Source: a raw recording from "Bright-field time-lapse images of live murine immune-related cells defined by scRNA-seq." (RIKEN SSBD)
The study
The depositors filmed single live mouse cells in bright field, then isolated them with an automated cell picker and assigned each a type by single-cell RNA sequencing. One set covers three cell lines (T cell, leukemia, hematopoietic progenitor); the other covers primary peripheral blood mononuclear cells (CD4+ T, CD8+ T and B cells).

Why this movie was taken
It is one of many recordings in a collection pairing live images with sequencing-defined cell types, and was not chosen for a particular event. It follows one primary CD4+ T cell. Imaging is unlabelled transmitted light (Nikon Ti2-E, 20x objective), one focal plane; grey levels are optical contrast and depend on focus, not a reporter. There are 30 frames, 1 min apart, 0 to 29 min. The field is a 32 x 32 µm crop, enlarged 4x from 100 x 100 pixels (0.08 µm per pixel as shown), with fixed contrast and no frames dropped or averaged. The crop appears re-centred on the cell in each frame (inferred), so travel across the dish cannot be read. No treatment, stimulus or control is recorded; medium, temperature and substrate are unknown.

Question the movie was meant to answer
What do the outline, size and internal texture of this CD4+ T cell look like over 29 min, and do they change?

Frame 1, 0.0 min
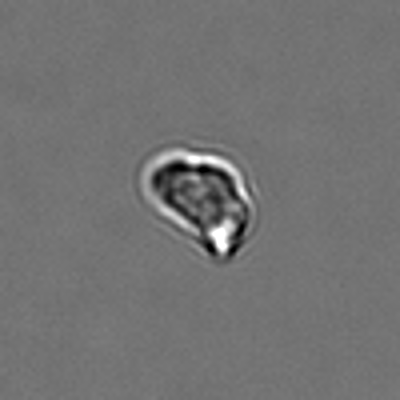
This is a single primary CD4+ T cell from mouse blood, and it is already polarised rather than resting as a sphere. It is roughly 9-10 µm long and 6-7 µm wide, with a broad, rounded end tapering to a narrow tip.

In a small lymphocyte, the nucleus fills most of the volume, and a thin rim of cytoplasm and an actin cortex surround it. The mottled interior is therefore probably mostly nucleus, its patches perhaps condensed chromatin, although unlabelled contrast cannot separate chromatin from overlying organelles or membrane folds.

In other motile T cells, actin polymerisation pushes the front forward while myosin II contracts the rear into a uropod, where the centrosome and many organelles gather behind the nucleus. The tapered end fits a uropod, and its intensely refractile tip suggests a thick or raised knob, partly a focus effect. A shallow indentation in the broad end's margin may separate two forming lobes. One frame cannot establish which end leads, and the re-centred crop hides travel.

No stimulus is recorded, so the film asks what this cell does unprompted: whether it keeps this polarity, remodels its outline or rounds up over 29 min. Its smooth, continuous border, without blebs, gives no sign of death now.

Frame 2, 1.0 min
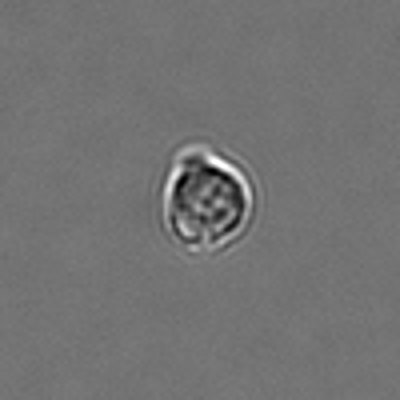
The T cell has pulled in its tapered end and become more compact within a minute, going from about 10 µm long to roughly 8.5 by 7 µm. The intensely refractile tip is gone, leaving only a small break in the margin at about the same end. This is the speed expected of a cortex reshaped by actin turnover and myosin II, and in other motile T cells uropods retract when rear adhesions release. A roll or tilt that turned the tip along the viewing axis could look similar.

At the opposite end, the cell now bears a low, narrow cap with a fainter edge than the rest of the outline. It is probably a thin, actin-driven protrusion, though a small bleb is possible. The shallow indentation did not develop into two lobes as I suggested.

The interior mottling has rearranged too, consistent with the nucleus turning or deforming, or with a different focal slice through it. The mostly intact border gives no sign of lysis.

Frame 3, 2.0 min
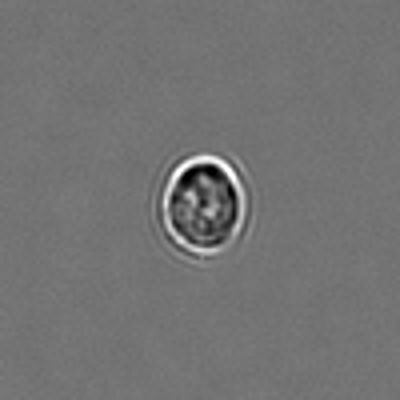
The T cell has drawn itself into a smooth, closed oval of about 8 by 6.5 µm, with the cap gone and the break in the opposite margin closed. Either the cap retracted or the cell body flowed forward to fill it, and the re-centred crop cannot distinguish these.

The cap lasted at most about two minutes. That suits a bleb, which in other cells retracts over 1-2 min as a new cortex forms beneath it and contracts (PMC4632591), but also a brief actin-driven protrusion. A cortex now under fairly even tension would probably give this outline, with little sign of front or rear. One short stretch of rim is clearly fainter than its neighbours, however, close to where the tapered end withdrew, so the cortex there may still be remodelling or the edge may slope differently. The slightly smaller profile need not mean lost volume, since a cell that rounds up also thickens.

The interior has rearranged again, with a dark crescent beneath the former cap. It could be displaced cytoplasm or nucleus, but it lies under the brightest part of the rim, so edge curvature or focus probably contributes. The border remains closed.

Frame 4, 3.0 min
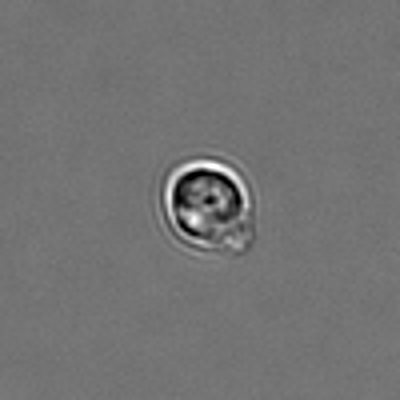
The T cell has broken its symmetry again, pushing out a small, irregular protrusion about 2-2.5 µm wide while the rest of the body rounds to roughly 7 µm. The smooth oval was therefore a brief pause. The protrusion lies opposite the former cap, slightly to one side of it and near where the tapered end withdrew. The cell may be re-extending its old rear or making a new front there, and the re-centred crop hides which.

The protrusion is lumpy and low in contrast, and the strong rim is interrupted at its base. This suits a thin, folded ruffle driven by branched actin better than a smooth, pressure-driven bleb, although a collapsing bleb or a defocused uropod could look similar.

Inside, the dark material now sits mostly away from the protrusion, with a bright patch nearby. Probably the nucleus has shifted or turned, leaving cytoplasm at the protruding side, but refocusing could contribute. The compact, still-refractile body argues against lysis.

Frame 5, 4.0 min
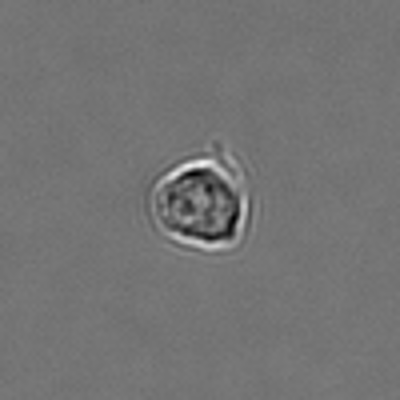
The T cell has withdrawn or folded away its lumpy protrusion and put out a much thinner one about a quarter of the way round its margin. The new process lies against the flank for 3-4 µm, with its faint tip reaching just over 1 µm beyond the body. It is probably an actin-supported ruffle seen edge-on, or a filopodium-like strand or trailing membrane tether. If the cell rolled, this could be the earlier protrusion seen from another side. So quick a relocation argues against a stably held front or rear.

The body has gone from round to angular, about 7.5 µm across, with a blunt corner where the old protrusion stood. Uneven cortical tension or local adhesion could produce this outline. On the side away from the process, the rim is weak and granular, perhaps because the cell is thinning into a new front there.

The interior's bright patch and strong dark crescent have gone, leaving finer mottling. Flattening or nuclear turning would fit, but the weaker overall contrast also suits a focus change. The border stays closed, without evident lysis.

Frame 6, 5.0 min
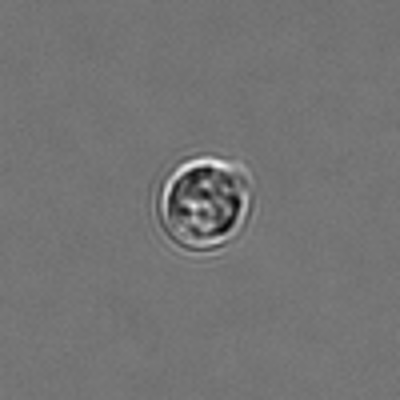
The T cell has rounded up a second time, losing its angular corners to become a nearly circular body about 7 µm across. Cortical tension, generated by myosin II pulling on actin, has probably evened out around the margin, and any local attachment holding the blunt corner may have released. The thin process no longer sticks out. A low, faint-edged cap about 2 µm wide now sits on the same flank, so the cell has probably drawn the process back into a broader fold or ruffle, although a small bleb filling a weak patch of cortex is possible. This persistence at one site slightly tempers my view that protrusions relocate freely.

The granular, weak-rimmed side did not develop into the new front I suggested; its border is now largely smooth and strong. The interior again shows coarse bright and dark patches, fitting a thicker, rounder cell with a turned or reshaped nucleus, though focus may contribute. Rounding with the border still closed looks like another shape cycle rather than death.

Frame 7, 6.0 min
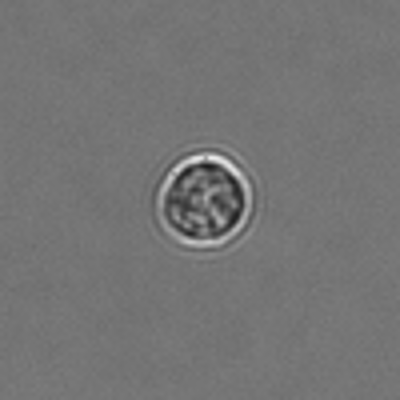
The T cell has drawn in or absorbed its flank cap, completing the rounding begun a minute ago. It is now a closed, nearly circular body about 7-7.5 µm across with no clear front or rear. Its cortex is probably under fairly even myosin II tension, with any actin-driven protrusion too small to see or pointing along the viewing axis. The site that carried the thin process and then the cap was thus active for only about two minutes, so it was not a lasting front. The cap's quick loss fits either a ruffle folding back or a bleb retracting.

The rim is broader and more even all round, as if the cell had become more spherical or lifted slightly, though a focus shift could do the same and makes the slight apparent widening poor evidence of swelling. Two tiny breaks in the rim might be surface folds or microvilli, but are too small to identify. The coarse interior patches have given way to finer mottling, which suits a turned nucleus or a different focal slice. The closed, refractile border still argues against lysis.

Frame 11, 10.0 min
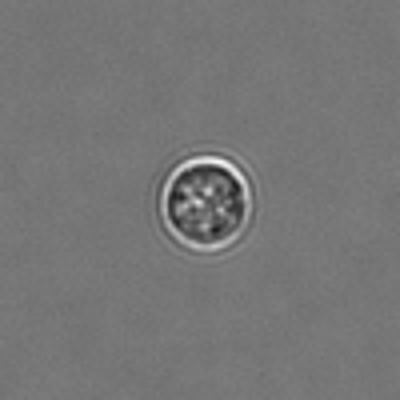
The T cell has stayed rounded for four minutes, far longer than the brief smooth oval at 2 min, so its early run of protrusions has at least paused. It remains a closed, nearly circular body about 7-7.5 µm across. Its actin-myosin cortex is probably holding fairly uniform tension, with no front or rear strong enough to break symmetry. One side tapered slightly at 9 min, with a weaker rim, but was round again by 10 min. This could be a small protrusion that failed, or a slight tilt. Loss of adhesion, cooling or light stress could also favour rounding, and the record cannot separate them.

The interior still rearranges each minute, most recently into scattered bright spots, while the rim changes little. A loosely attached cell rolling in place would explain this, as would nuclear turning or organelle movement; small focus shifts may add to it. The two tiny rim breaks vanished within a minute, so they were not lasting damage. Stable size and an intact border give no sign of swelling or lysis.

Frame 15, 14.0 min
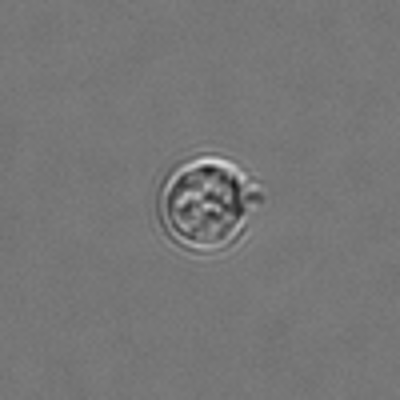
The T cell has ended its rounded pause and is protruding again, so whatever kept it round had not disabled its cortex. It was still a closed circle at 11 min. By 12 min one part of the rim had broken into a granular patch, and a minute later the cell tapered there into a faint, lumpy fold. Local weakening of the cortex followed by branched-actin ruffling would probably give this sequence.

By 14 min the body had rounded again to about 7 µm, bearing a compact knob roughly 2 µm wide and about one-sixth of the way round from the fold. The cell may have replaced one protrusion with another, or rolled and carried the same one along. The knob could be a folded ruffle, a bleb or a small uropod.

The margin under the knob is flattened and dark, perhaps cortex or nucleus held back from the protrusion, though edge optics may contribute. With only this local interruption of the rim and a stable body size, nothing suggests lysis.

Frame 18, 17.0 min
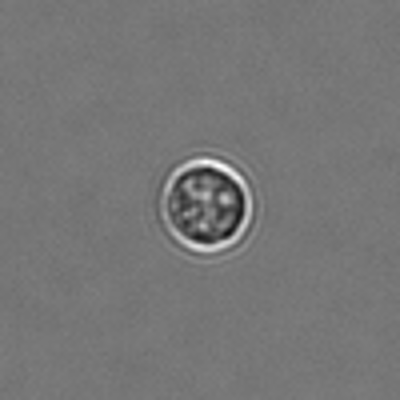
The T cell has lost its knob and returned to a closed, nearly round body about 7 µm across, its third rounding in this film. The knob was gone from the outline by 15 min, when a very dark spot beside a bright one lay just inside the margin where it had stood. The cell probably drew the knob back and folded it into the surface, or rolled so that it overlay the body. A tiny particle some 12 µm away in the knob's direction appears only at 15 min. A shed fragment is possible, but passing debris is as likely.

At 16 min a narrow break in the rim remained near the old site, and it had closed by 17 min. This fits the actin cortex being rebuilt where the protrusion had been and tension evening out. Loss within a minute argues against a stable uropod, but not between bleb and ruffle. The interior still rearranges each minute without swelling or lysis.

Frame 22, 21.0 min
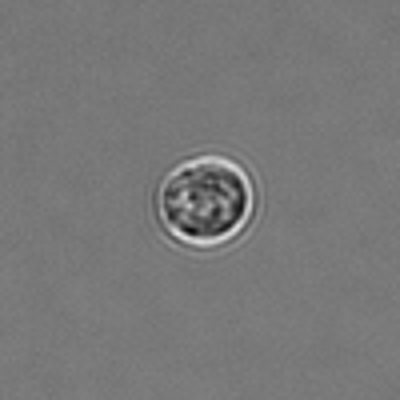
The T cell has mostly held its third rounding through these four minutes, staying a closed body about 7-7.5 µm across with no distinct protrusion. Even tension in its actin-myosin cortex probably keeps it compact, as in the earlier 6-11 min pause. Together they suggest that this cell alternates between bouts of protrusion and rounded rests.

The resting cell is not stationary, however, because it turned as a whole between 18 and 19 min. Its mottling and a small notch in its rim both moved about 40° round the same way, so surface and contents rotated together, as expected of a loosely attached cell. In the other minutes the interior matches no rotation of the previous frame better than chance, so rolling out of the plane, nuclear turning and focus remain inseparable there.

By 21 min one flank is flatter and the cell slightly oval. Its rim there is uneven, but this side has looked dimmest in every rest, as the same side does in a B cell from the same collection, so its faintness alone is poor evidence of a weak cortex. The flattening could be a local loss of tension before another protrusion, or a small roll or tilt; the 9 min taper came to nothing. Nothing indicates swelling or lysis.

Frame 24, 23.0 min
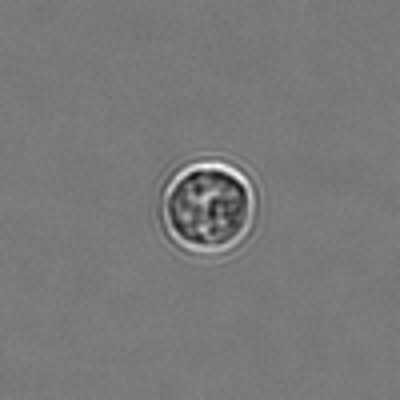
The T cell has evened out its flattened flank and kept its third rounding, so the flattening at 21 min did not lead to a protrusion. By 22 min the cell was again a closed circle about 7 µm across, and it remains so at 23 min. Like the taper at 9 min, this was probably a brief dip in cortical tension that actin and myosin II corrected, or simply a tilted view of the cell. A locally faint rim came just before the protrusion at 3 min and at the start of the bout at 12 min, but led to nothing at 9 min, so it is an uncertain guide to where the cortex will give way.

The interior changes to coarser patches. A small dark spot lies about 0.5 µm nearer the margin in each of the three frames, but the mottling as a whole resembles the previous frame no more than chance would allow. With so many similar spots this match could be coincidence, so it is not evidence of slow rolling. The cell's contents, or its orientation, change faster than one frame per minute can follow. Steady size and an unbroken rim suggest a resting cell rather than a swelling or lysing one.

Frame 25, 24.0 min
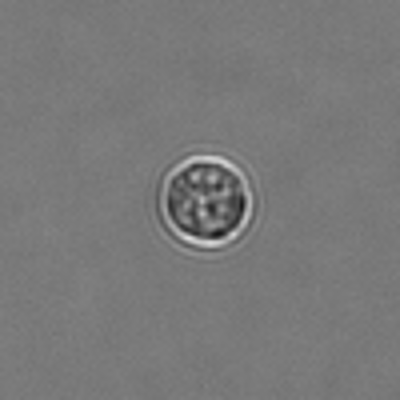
The T cell is still resting in its third rounding, a closed, nearly circular body about 7-7.5 µm across, so its actin-myosin cortex is probably still holding fairly even tension. One stretch of margin is slightly flatter, and another stretch of rim has a tiny step. These could be surface folds or small local differences in tension, but similar irregularities have already faded without a protrusion.

The interior has broken up into smaller bright and dark spots. A dark patch near the centre and a small dark spot off to one side lie close to where similar ones stood a minute ago, but the rest of the mottling does not match, so they cannot be taken as the same structures. Movement of organelles or chromatin, another turn of the whole cell like that at 18-19 min, or a changed focal slice could each alter the texture this much. The dark band beneath the rim has shifted to nearly the opposite side, so a tilt or roll is possible.

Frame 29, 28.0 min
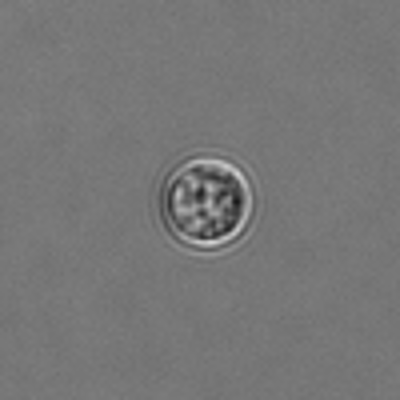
The T cell has stayed rounded through these four minutes, about 7-7.5 µm across. With no distinct protrusion seen since 17 min, this is its longest rest in the film. Its actin-myosin cortex probably still holds fairly even tension, but is not inert. At 26 min a gap of about 2 µm opened in the bright rim, where the rim had a tiny step at 24 min, with faint, granular material at the margin; by 27 min it had closed. That could be a tiny ruffle or bleb that failed to grow, or a surface fold tilted into view. Prompt closure and stable size argue against a lasting rupture.

At 27 min a longer stretch of rim, about a quarter of the margin, was very weak about a third of the way round from that gap, beside coarse bright patches. Some of this faintness is shading, since that flank is always the dimmest, but the rim was much fainter there than in earlier rests. By 28 min the outline was closed and nearly circular again, with the rim on that side still thin. The irregularity may have arisen separately, or the cell may have rolled. The interior keeps rearranging each minute, so no internal structure can be followed. The slightly thinner final rim could reflect focus and does not show a change in the cortex.

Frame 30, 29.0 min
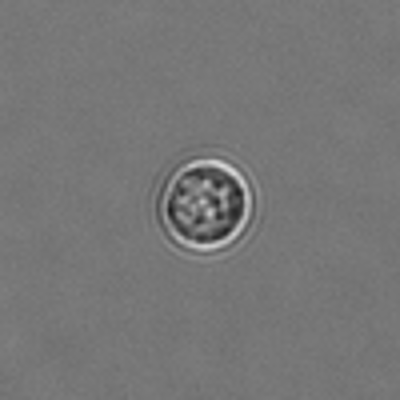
The T cell ends the film still at rest, a closed, nearly circular body about 7-7.5 µm across and very slightly oval, with no protrusion. Its actin-myosin cortex is probably still under fairly even tension. The rim looks thicker again after its thinner appearance a minute ago, which suits a small focus or height change better than a remodelled cortex.

Inside, the coarse patches have given way to finer spots enclosed by a more continuous dark margin. Nuclear turning, organelle movement or a different focal slice could each produce this.

Over 29 min, the cell lost its initial polarity within about two minutes, then protruded briefly at 3-5 and 12-14 min and has stayed mostly round since 17 min. My suggestion of alternating bouts and rests was too strong: with only two clear bouts after the first rounding, a gradual quieting, perhaps from lost adhesion or imaging conditions, fits equally well. Stable size and a closed border still give no evidence of swelling or lysis.

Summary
A small T lymphocyte is mostly nucleus inside a thin actin-myosin cortex. In other motile T cells, actin pushes out the front while myosin II contracts the cortex and rear, so shape reports their balance. This CD4+ T cell began polarised, about 9-10 µm long, with a tapered end that fits a uropod. It withdrew that end by 1 min and was a smooth oval by 2 min. It then made a lumpy protrusion at 3 min, a thin process at 4 min and a low cap at 5 min, and was round from 6 to 11 min apart from a slight taper at 9 min. A second bout gave a granular patch at 12 min, a fold at 13 min and a knob at 14 min. The knob had left the outline by 15 min, and the rim had closed by 17 min. The cell then stayed mostly round, 7-7.5 µm across, turning as a whole by about 40° between 18 and 19 min, with slight flattening at 21 min and passing rim irregularities at 26-27 min. Even cortical tension probably held this shape. Nothing indicated swelling or lysis.

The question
The movie answers this clearly for outline and partly for size and texture. The outline changed from tapered (0 min) to angular with a thin process (4 min) to nearly circular (10, 23 and 29 min), with a second protrusive bout at 12-14 min. The longest dimension fell from about 9-10 µm to 7-7.5 µm, and the rounded diameter then stayed steady. Volume cannot be judged, because a rounding cell also thickens. The interior stayed mottled but usually kept no more resemblance to the previous minute than to distant ones. At 18-19 min a turn of the whole cell explains the change; elsewhere one unlabelled focal plane cannot say whether chromatin, organelles, rolling or focus caused it. One cell cannot show what is typical of CD4+ T cells.

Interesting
First, the cell lost polarity and largely stopped protruding without a recorded stimulus. The quieting is clear, its cause unknown: lost adhesion, cooling, light stress or normal resting behaviour. Filming does not always quieten a cell: in the same collection another CD4+ T cell kept protruding and rounding up, and a B cell began protruding only after more than 20 min of rest. In other work serum made a fraction of human naive T cells polarise only transiently (PMC10562802), so the starting shape may be the end of an earlier response. Filming many cells on ICAM-1 or a non-adhesive surface, at controlled temperature and varied light dose, would separate these.

Second, its protrusions lasted only a minute or two at one place, yet the 3 min protrusion and the 13 min fold both pointed roughly where the tapered end had withdrawn. That could be a lasting weak or adherent site, or chance, since the cell can turn. The rim was faint near that site at 2 min and again at 12 min, but faint stretches at 9, 26 and 27 min came to nothing. Perhaps the cortex often weakens locally but usually repairs before a front forms, although uneven shading of the rim makes faintness alone weak evidence. I am moderately sure the protrusions were brief, but unsure whether they were ruffles or blebs. F-actin and membrane labels imaged every few seconds would distinguish them, and Arp2/3 or myosin II inhibitors would test the mechanism.

Third, the interior kept rearranging while the outline stayed round. The 18-19 min turn, in which the mottling and a rim notch moved together, shows that the whole cell can rotate, so rolling probably explains some of the rest. Nuclear turning, organelle movement and focus could contribute too, and their shares are unknown. Tracking a DNA dye and surface-bound beads in three dimensions would tell these apart.

